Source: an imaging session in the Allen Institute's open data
# A motor cortex neuron that earned water by returning to its resting range

A mouse was given water whenever one neuron in its motor cortex became active enough. After seven slow trials, the time needed to earn a drop fell from about eight seconds to about two, and it stayed there. This looks like a neuron being trained to fire more. But before the task began, the neuron had been about as active as in the fast trials. The unusual period was the opening of the task, when it sat 29% below its resting average. Much of the improvement was its recovery from that dip.

The neighbouring cells followed two opposing patterns. In one, a small, tightly coupled ensemble fired at rest and in the lulls of the task. In the other, a sequence of different cells marked the start of the trial, the approach of the water spout, and the beginning and end of licking. The rewarded neuron was a full member of neither. It burst freely at rest, in trials and between trials, and the one event that reliably stopped it was drinking the water it had earned.

## The circuit and the task

The cells lay 125 micrometres deep in primary motor cortex, in the upper part of layer 2/3, in a head-fixed, eight-month-old male mouse. Excitatory neurons in this layer combine input from sensory cortex, the thalamus and one another, and pass the result to the deeper layers that send commands out of the cortex. Here they carried GCaMP6s, a protein that brightens when a cell fires and fades slowly afterwards. A microscope followed 22 hand-picked cells about 19 times a second, through nearly four minutes of rest and then 20 minutes of the task.

One cell, the conditioned neuron, drove a motorised spout. Each trial began with the spout withdrawing and a sound cue. Whenever the neuron's brightness exceeded a threshold, the spout stepped towards the mouth, faster for a brighter signal. If it travelled 6 millimetres within ten seconds, a lick released water. The next trial began only after a delay and after the neuron had stayed below threshold for half a second. The threshold never changed during the task, and the mouse earned water on 77 of 80 completed trials.

Other work with this kind of task found that mice improve over tens of trials, and that the conditioned neuron increases its activity more than most of its neighbours (Daie and colleagues, 2026, bioRxiv preprint). That protocol deliberately picks a neuron that is active and responds only weakly to the start of a trial. The measurements below all come from one session in one mouse, whose earlier training is unknown. Responses are given in standard deviations of each cell's own signal.

## The conditioned neuron improved largely by recovering

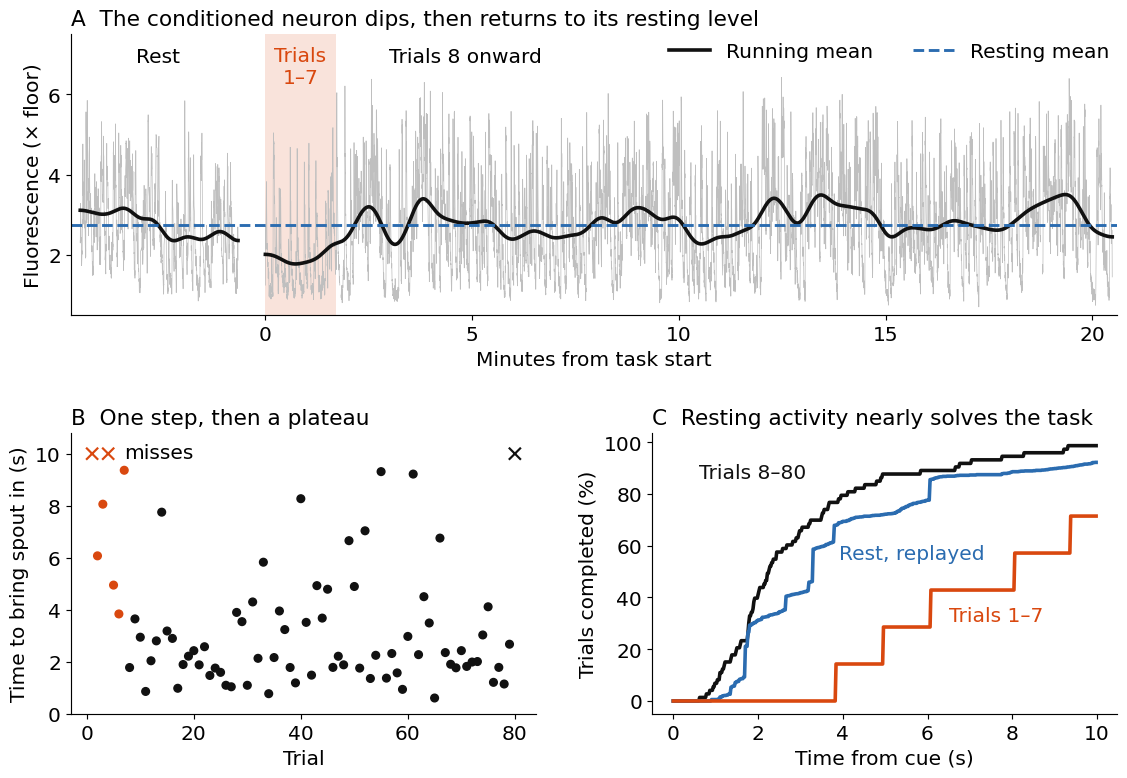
The neuron was busy from the outset (panel A). At rest its average brightness was 2.75 times its floor, the level it sank to in long silences. Over the first seven trials, which lasted 102 seconds, it averaged only 1.95 times the floor. No other stretch of that length, at rest or later in the task, was as low. From the eighth trial onward it averaged 2.83, within 3% of rest. Its time above the reward threshold followed the same course: 58% at rest, 26% in the opening trials and 60% thereafter.

Rest was not steady, however. The neuron averaged 3.1 times its floor in the first half and 2.4 in the second, so nearly half of the dip had developed before the task began.

Performance changed in one step (panel B). The median time to bring the spout in dropped from 8.1 to 2.2 seconds, a break that rarely arises when trial order is shuffled (p = 0.003). The following 73 trials brought no further gain (rank correlation with trial number, 0.06). Movement of the brain under the microscope accounted for only about a sixth of the dip.

The resting activity would itself have been nearly good enough (panel C). Played through a model of the spout that reproduces the real trial times (r = 0.90), it succeeds on 92% of imaginary trials, with a median time of 3.3 seconds. It would have collected 3.9 rewards a minute. The mouse, from trial eight onward, collected 3.8. This is partly by design, since the threshold was set near the middle of the neuron's resting range.

Real trials were about a second faster than the replayed ones and succeeded 99% of the time. That is weak evidence of learning, because rest holds only about 15 imaginary trials, and its first half alone gives a median of about two seconds. Something did change, though. The neuron's bursts, meaning rises of about one standard deviation within 0.4 seconds, came about 14 times a minute later in the task, against 10 at rest. Its activity had become more sharply divided into bursts and pauses around the same mean. That could be a modest learned change, or it could reflect the difference between resting and working for water. The simplest explanation for the large early step is that a normally active cell came out of a lull, which the start of the task may have deepened.

## Its bursts ignored whether water was on offer

A neuron under skilled control should fire when the spout can move and fall quiet afterwards, because activity between trials postpones the next chance to drink. This neuron made no such distinction. From trial eight onward it burst 17.2 times a minute during trials and, drinking aside, 17.4 times a minute between them. Over the whole task, only 75 of its 294 bursts, about a quarter, began while the spout was under its control.

The start of a trial added little, as expected if the cell was chosen in the usual way. Across the session, 16 bursts fell in a 0.4-second window just after the spout withdrew, and 12 in the 0.4 seconds before it did. On average the neuron was already brightening before the cue. The rules can produce that appearance, since they start each trial just after a pause, and pauses in a busy cell soon end.

The untimely firing was costly. Waiting for the neuron to fall quiet took 379 seconds, or 31% of the session, more than the 273 seconds spent on the trials themselves. Twelve waits exceeded ten seconds and the longest lasted 36. Daie and colleagues also saw longer gaps between trials as conditioned neurons became more active. Here a single burst was enough on 48 of the 77 rewarded trials, so the circuit was probably under little pressure to time its output.

## Drinking silenced the neuron that earned the drink

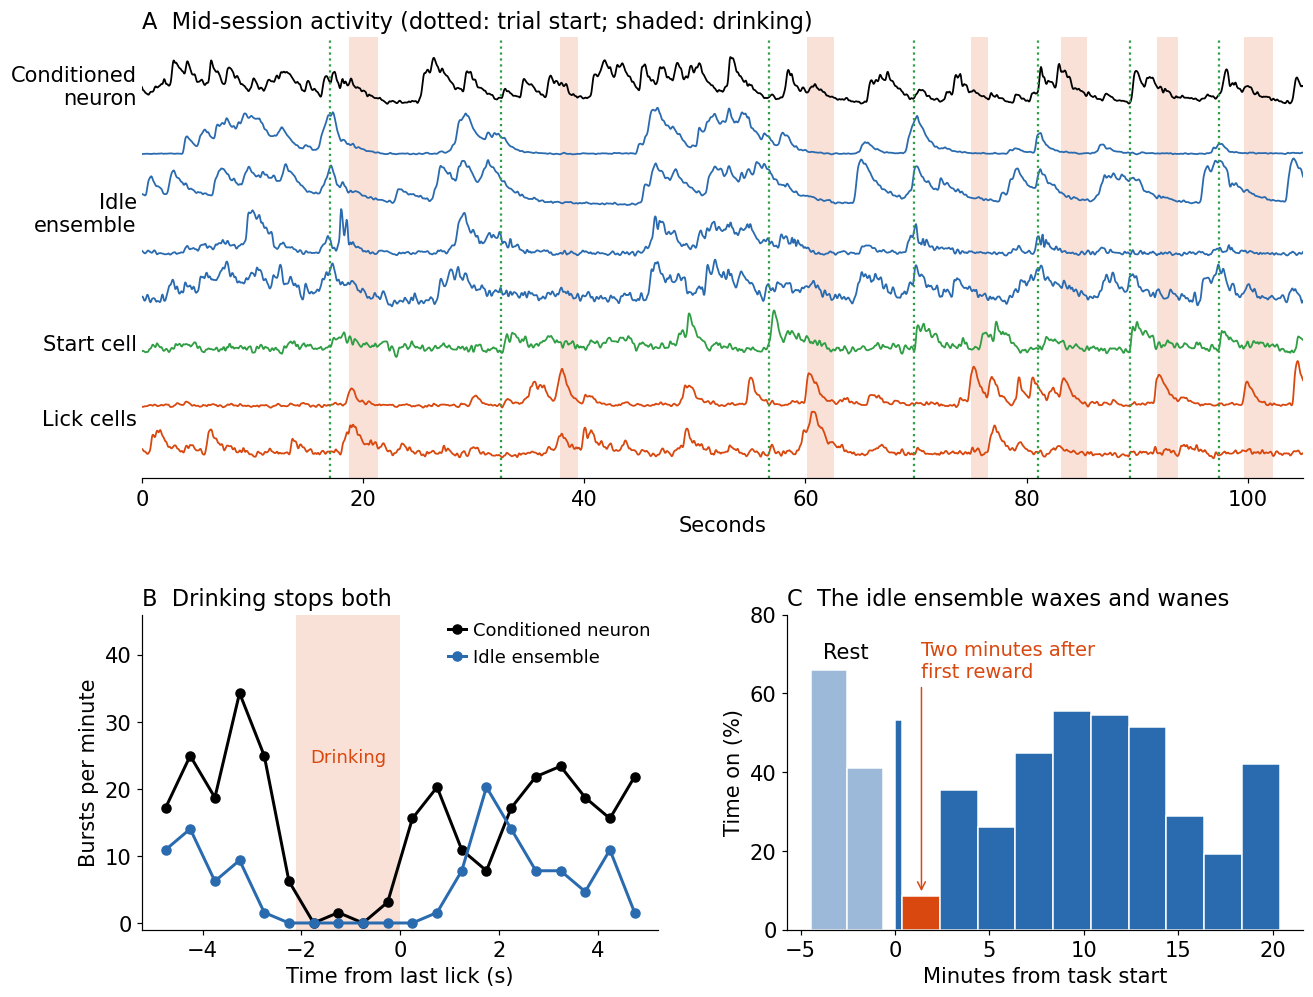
Each reward set off a bout of licking at about seven licks a second, lasting a median of 2.1 seconds. During these bouts the conditioned neuron almost stopped (panels A and B). In 163 seconds of drinking it began 2 bursts, where chance timing predicts 39. This was not exhaustion after the burst that won the reward, because matching intervals after bursts between trials held about 43. Bursting resumed within half a second of the last lick.

Suppression was the majority response. One to two seconds into drinking, 13 of the 22 cells were reliably below their session average and only 3 were above it. Since some cells brightened while others dimmed, a general change in background glow cannot explain the pattern.

The circuits for licking may recruit local inhibitory neurons, or withdraw an excitatory input that these cells otherwise receive. Inhibitory neurons were not recorded, so this remains a guess.

## An idle ensemble fell quiet for two minutes early in the task

Four other cells rose and fell together in waves lasting seconds. Their pairwise correlations were 0.49 to 0.76 at rest and 0.51 to 0.84 during the task, when the typical pair of cells had a correlation of just 0.03. Call them the idle ensemble, although the mouse was not necessarily still when they fired. The two most alike could be parts of one neuron, and the dimmest may partly reflect background glow, but the two brightest members often fired separately and are clearly distinct.

The ensemble was on, meaning above its task average, for 55% of the rest period and 53% of the 22 seconds before the first reward (panel C). It switched off as the second trial began, some five seconds before that first drop, and in the two minutes after the drop it was on only 8% of the time. Even between trials the figure was just 10%. One member, which had never paused for more than 13 seconds at rest, produced no large event for 106 seconds, while the brightest kept firing at about half its resting rate. The ensemble then came back, but waxed and waned, filling between 19% and 56% of each later two-minute stretch.

Later trials brought brief shutdowns. The start of a trial cut the ensemble's burst rate from 15–20 a minute to 4 or fewer for two seconds. If the trial dragged on, it burst about 13 times a minute, matching its average between trials. None of its 185 bursts began during drinking, where chance predicts 25. It stayed off for about a second after the last lick and rebounded at 1.5 to 2 seconds, well after the conditioned neuron had resumed. During the task it ran opposite to the ten task-driven cells described below (r = −0.32), even between trials (r = −0.28).

Cortex is known to switch between quiet and active waking states, and in sensory areas the switch is driven by the thalamus and by acetylcholine from the basal forebrain (Poulet and Crochet, 2019, Frontiers in Systems Neuroscience). The ensemble may mark the quiet state. On this reading, the first trials and rewards roused the mouse for about two minutes, after which it relaxed between rewards. Pupil size and body movement were not available to confirm it. The estimated focal depth did shift with the ensemble, by 1.3 micrometres (r = −0.56), as a change in posture or blood flow might cause. That is far too little to explain a fourteenfold range of brightness in the brightest member, and the four cells stayed correlated after allowing for motion (0.35 to 0.83).

It is tempting to blame the same arousal for the conditioned neuron's early dip, and the two episodes largely overlap. But the link is loose. The neuron was already low before the first reward, and it recovered about 40 seconds before the ensemble. The two were only weakly correlated (r = 0.20), and the ensemble's activity before a trial did not predict how quickly the spout would arrive.

## A sequence of cells marked the trial and anticipated the tongue

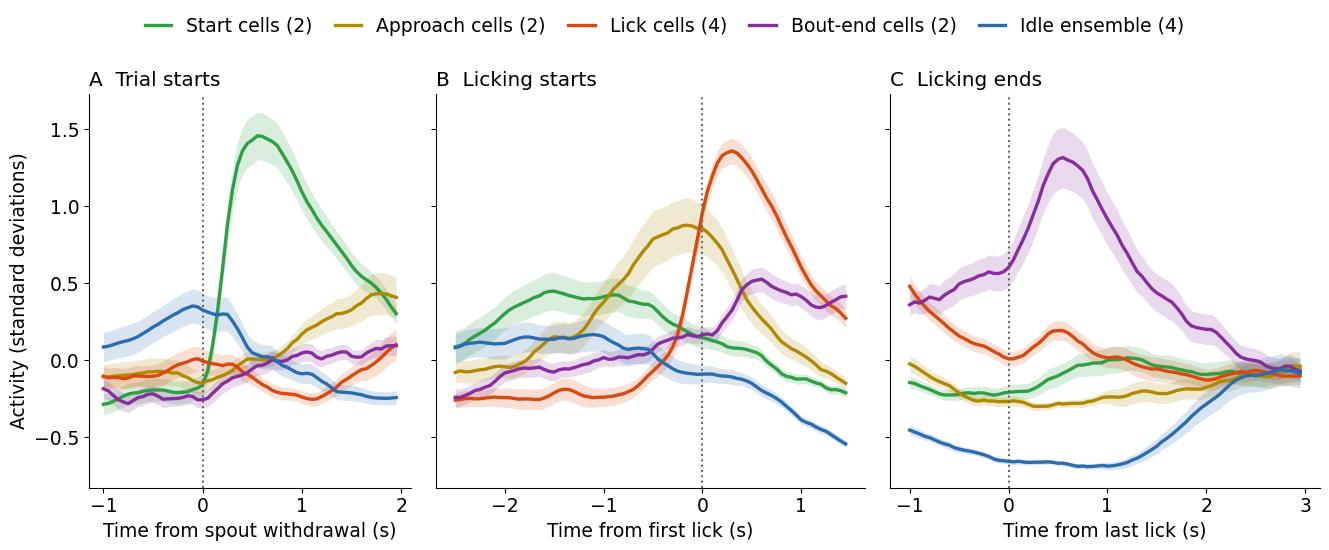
Ten cells divided the trial among them. Two start cells brightened by 1.2 and 1.6 standard deviations when the spout withdrew, rising on at least 96% of trials (panel A). They reached half their peak in about 0.2 seconds, just as the sound cue arrived. That favours the retreating spout as the trigger, though a timing error of a tenth of a second would leave room for the cue. The size of their response did not predict how quickly the trial would be completed.

Two approach cells came next, their average activity reaching half its peak 1.0 and 0.7 seconds before the first lick (panel B). The slow climb blends separate events, which one cell produced on about half of trials and the other on about a fifth. Four lick cells followed, each firing at the start of roughly half to three-quarters of bouts. Three reached half their peak 0.26, 0.14 and 0.09 seconds before the tongue touched the spout, and the fourth 0.11 seconds after. These four were almost silent at rest, with fewer than one event a minute, against four to ten during the task. They faded while the tongue was still working, so they marked the launch of a bout more than its continuation.

Two further cells peaked as drinking finished (panel C), and both tracked the end itself. When a bout ran a second longer, their rises came about a second later. One tended to rise just before the last lick. The other fired strongly after only a quarter of bouts, but with striking precision: 0.35 seconds after the last lick, typically to within 0.05 seconds. It may accompany a closing movement such as a swallow. The order of the eight approach, lick and bout-end cells was nearly identical in odd and even trials (rank correlation, 0.98).

Signals that precede both the start and the end of licking bouts are also known in the cerebellum (Gaffield and colleagues, 2022, eLife). The cortical sequence may be part of a wider loop that opens and closes each action. Firing before contact does not prove that these cells command the tongue, because the jaw and tongue begin moving before contact is registered.

## Bursts led to licking only when they moved the spout

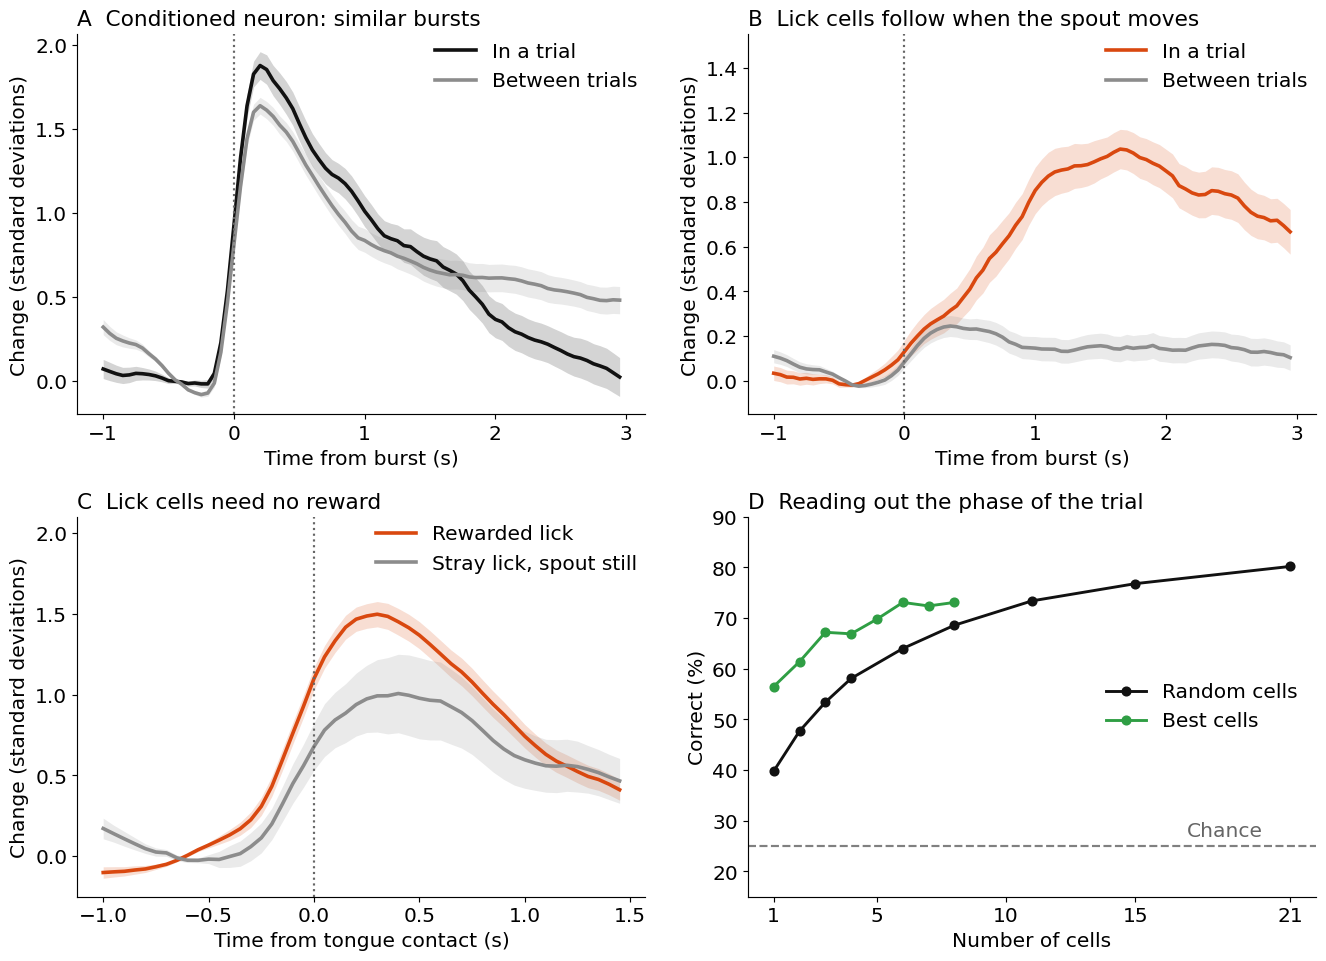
The conditioned neuron typically burst 1.3 seconds before the reward, ahead of the lick cells. It might therefore seem to be the first link in a chain that produces licking. Its many bursts between trials test this, because they were of similar size (panel A) but moved nothing.

Of 60 bursts in the body of a trial, 75% were followed by a lick within two seconds, and the lick cells rose by 0.92 standard deviations. Of 156 bursts between trials, only 2% were followed by a lick, although the spout was normally still within reach. The lick cells rose by just 0.15 (panel B). That small remainder suggests some shared input, but the other 21 cells together predicted only 15% of the conditioned neuron's variance.

The lick cells, for their part, needed neither a moving spout nor a new reward. On 20 occasions the mouse made a stray lick at the stationary spout after it had finished drinking. The lick cells rose by 0.91 standard deviations, about two-thirds of their response to a rewarded lick, and again began before contact (panel C). About half of their events came more than a second from any recorded lick, so they may follow mouth movements more generally. The approach cells showed no reliable response to stray licks. They may reflect the incoming spout or the expectation of water, though about half of their events fell between trials.

The path from the conditioned neuron to the lick cells thus appears to run mostly outside the brain. The neuron moves the spout, the mouse senses it coming, and other cells accompany the lick. An internal signal that blocks licking between trials could also contribute, since the mouse had just emptied the spout.

## A handful of neighbours revealed the phase of the trial

The neighbours carried enough information to distinguish four moments: just before a trial, just after its start, just before the first lick, and mid-drink. The conditioned neuron is left out here, because the rules tie its activity to those moments. On held-out trials, one randomly chosen cell identified the moment 40% of the time, against 25% by chance (panel D). Four cells reached 58%, eight reached 69% and all 21 reached 80%.

Well-chosen cells did better. The best single cell, a start cell, gave 56%, and the best three gave 67%, nearly matching eight taken at random. Accuracy was still rising at 21 cells, probably because each cell covers only part of the trial and responds with variable strength. These cells were hand-picked, so a random sample of the layer might need to be larger.

## What this session suggests

This small sample of upper motor cortex held three kinds of activity side by side: an ensemble that fired in the lulls, a sequence tied to the events of the trial, and a busy neuron that paused mainly for drinking. The interface was connected to the last of these, and that neuron's ordinary activity was nearly sufficient to run it.

None of this contradicts learning in other sessions, or rules out some learned change in this one. It does show that the first trials of a task can be a poor measure of what a neuron normally does. Judged against those trials, this cell more than doubled its time above threshold, to 60%. Yet at rest it had already spent 72% of one two-minute stretch above that threshold, and 43% of the next.

